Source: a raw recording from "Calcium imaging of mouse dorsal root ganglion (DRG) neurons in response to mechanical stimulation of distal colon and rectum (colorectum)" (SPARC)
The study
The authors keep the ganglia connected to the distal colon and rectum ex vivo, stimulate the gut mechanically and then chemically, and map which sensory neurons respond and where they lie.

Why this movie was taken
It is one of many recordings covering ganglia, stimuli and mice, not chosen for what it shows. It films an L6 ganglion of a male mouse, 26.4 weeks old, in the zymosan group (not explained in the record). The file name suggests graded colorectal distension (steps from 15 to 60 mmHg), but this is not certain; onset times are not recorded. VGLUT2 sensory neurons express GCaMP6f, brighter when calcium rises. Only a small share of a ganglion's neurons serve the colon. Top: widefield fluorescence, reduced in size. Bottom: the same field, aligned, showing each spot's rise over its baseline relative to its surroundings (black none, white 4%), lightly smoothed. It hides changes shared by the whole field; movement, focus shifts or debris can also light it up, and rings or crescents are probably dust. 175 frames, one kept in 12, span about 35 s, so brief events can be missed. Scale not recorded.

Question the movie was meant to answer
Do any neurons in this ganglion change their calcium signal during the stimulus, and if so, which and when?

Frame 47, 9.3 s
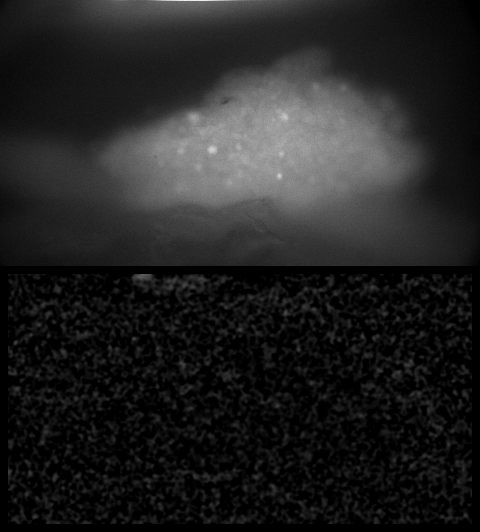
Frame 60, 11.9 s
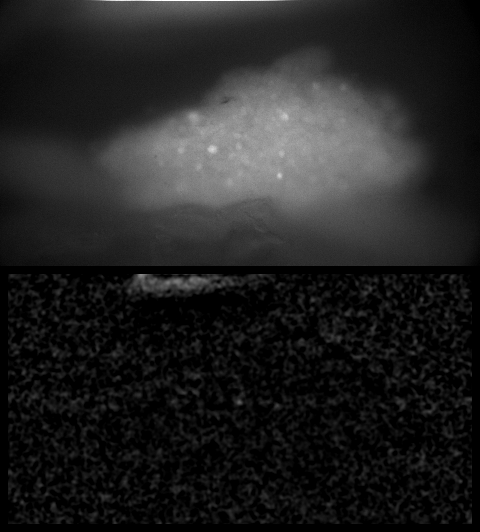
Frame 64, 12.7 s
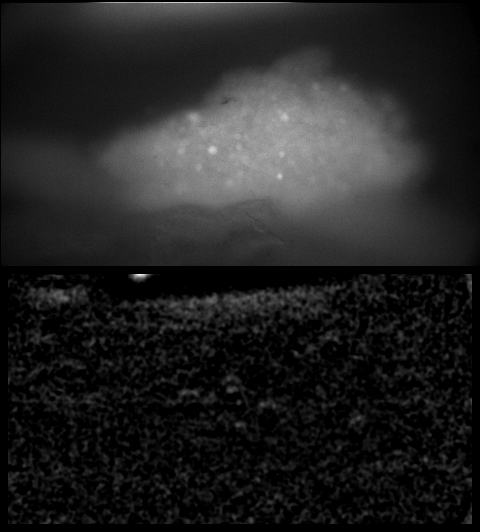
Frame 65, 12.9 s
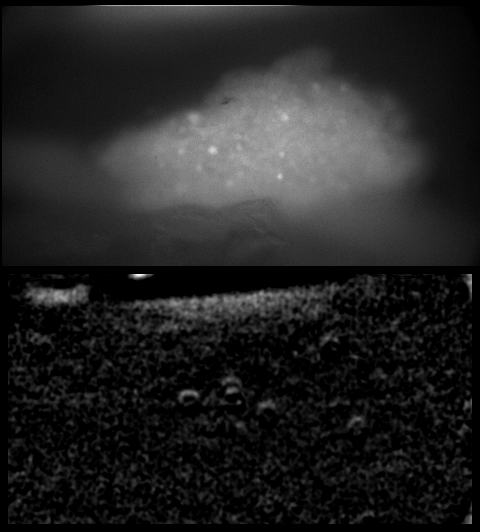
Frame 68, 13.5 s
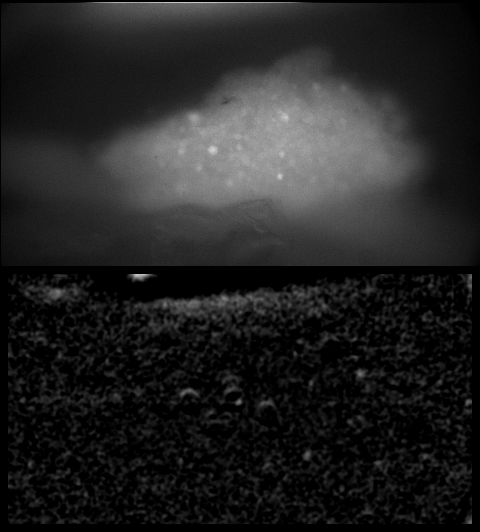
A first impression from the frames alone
A faint spot dismissed as displacement appears near the start of all four periods. The notes treat this spot as following the tissue shift. The close-ups show a compact spot at what looks like the same place at 6.8 s, when there are no crescents, faintly at 13.5 to 13.9 s, from 19.5 to 22.9 s, and from 25.9 to about 29 s with its clearest rise near 27.0 s. Its presence in the first period without visible displacement weakens the motion reading. It may be a small or deep distension afferent, active from the lowest step. It is near the noise, so this is a candidate only.

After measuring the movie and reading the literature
Faint spot is probably a gut-stretch neuron
A faint dot that had been dismissed as tissue movement brightens in all four rounds of probable gut stretching and does so again in a second recording of the same ganglion, so it is probably a real, small or out-of-focus nerve cell.

Colorectal distension tugs on the ganglion, so dust on the optics can seem to flash in the aligned movie whenever the gut is stretched. The question was whether a tiny spot beside such flashes is a cell. It probably is, but the decisive full-rate trace cannot be made from one frame in 12, and no pressure record exists here.

The spot brightens in 4 of 4 rounds, from 6.4, 12.9, 19.1 and 25.3 s, to 0.84-1.71%. The lower panel's clipping, smoothing and baseline did not create it: the plain fluorescence panel rises in all four rounds. Both panels come from aligned, reduced and thinned frames, so alignment errors and missed brief events remain possible.

Being locked to the steps is not proof: three of seven dust sites are too. Three other facts favour a cell. In round one the spot rises while edge bands and dust arcs are flat. In round four it fades while the shift grows. And in another distension recording, Lyr1_3d, the ganglion lies 4.5 px lower; the spot moved with it and the dust did not. There it is nearly as wide as neighbouring neurons and rises in 4 of 4 rounds. The same camera position in an L2 ganglion is blank.

Some measurements do not help. In Lyr1_3d the upper-panel step correlation is unremarkable, 38th of 250 local maxima, and weaker once shift is removed. Lyr2_2d is weak. A faint tissue mark with changing focus would also move with the ganglion; round one argues against it, but focus was not measured separately.

The reader's timing needs one change. Steps are about 6.3 s apart, so the first probably starts near 6.2 s and the earlier events precede it. In the main movie and Lyr1_3d the spot then responds promptly from the first step and lasts through most of each one. Step times and pressures are inferred, the pressures from the file name and the lab's protocol.

Its class is open. Small rises in two shear recordings (about 0.4%, windows chosen after looking) hint at a muscular-mucosal afferent; otherwise it is low-threshold muscular. A process of another cell is not excluded.

Biologically this is ordinary. The same lab reported that 34% of L6 colorectal afferents are low-threshold muscular and 18% muscular-mucosal, and its 2021 paper uses the same classes. All that is left as new is this one faint cell, in one ganglion of one mouse, which should move from the artefact list to the probable-neuron list. Nothing here speaks to zymosan.

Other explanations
Displacement or dust artefact (about 5%). For: crescents appear in rounds 2-4, distension drives both, and 3 of 7 dust sites correlate with the steps. Against: round 1 without movement; co-movement with tissue by 4.5 px in Lyr1_3d; single-signed spot; blank L2 control.

Residual misalignment or focus change over a static bright mark (about 6%). For: the spot lies on a faint bright blob, and a tissue mark would also move with the tissue, so test (3) does not exclude this. Focus change was not measured separately. Against: round 1 without shift; fading in round 4 while shift grows; silence at about 17-18.5 s with a 1-row shift.

Scattered light from another neuron (about 4%). For: correlation with the right-hand neuron is 0.75 raw and 0.48 after removing slow trends. Against: it is a separate compact peak, smaller than that neuron and about 50 px away.

Stem axon of another responding neuron (not excluded, about 6%; would still be a calcium signal). For: small; shared timing. Against: in Lyr1_3d it is round and nearly as wide as neurons.

Class is open. Shear windows rise 0.39% (7th of 542 maxima, Lyr0_3s) and 0.41% (17th of 582, Lyr1_4s), a check: a hint of muscular-mucosal only, far below the authors' criterion (3% within 200 ms).

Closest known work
Nearest: PMC6513768 (opened, passages read). Same lab, reporter and preparation; of 791 colorectal afferents, L6 had 34% low-threshold muscular and 18.4% muscular-mucosal, scattered across the ganglion. Same: an L6 cell responding to every distension step. Differs: younger mice (8-14 weeks); no mention of zymosan in the passages read; this cell is much fainter.

PMC7991386 (opened): same classes in 456 neurons, with explicit handling of movement artefacts. Differs: does not discuss, in the text read, faint step-locked units beside dust arcs.

Left as new: only the identification of this one faint cell.

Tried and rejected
Spot as a simple function of displacement: rejected in the main movie. Fixed camera mark: rejected by co-movement with tissue in Lyr1_3d and the blank L2 control.

Measurements that went against or did not help:
- Generic top-20-frame amplitude test: only the 90th percentile of tissue sites in main, 94th in Lyr1_3d, 78th in Lyr2_2d (best of shifted sites, neurons and dust included).
- In the last 4 s before the end of the stimulus in round 2, and in step gaps, the trace is noisy; residual upper-panel registration jitter is about 0.5 px.
- Lyr2_2d: r=0.46, top 0.5% of tissue pixels, but 25th to 43rd among 715-732 maxima in rounds 2-4; first onset late (8.45 s); poorer local match (0.87).
- Lyr1_3d upper panel: 38th of 250, 78th of 279 with shift removed; the spot is larger at shifts of -1 to -4 rows (1.03-1.73%) than at zero (0.21%), because those frames are round 4.
- Dust sites reach r=0.63 in the main upper panel.
- Correlation with the right-hand neuron.

Literature searches found no closer result.

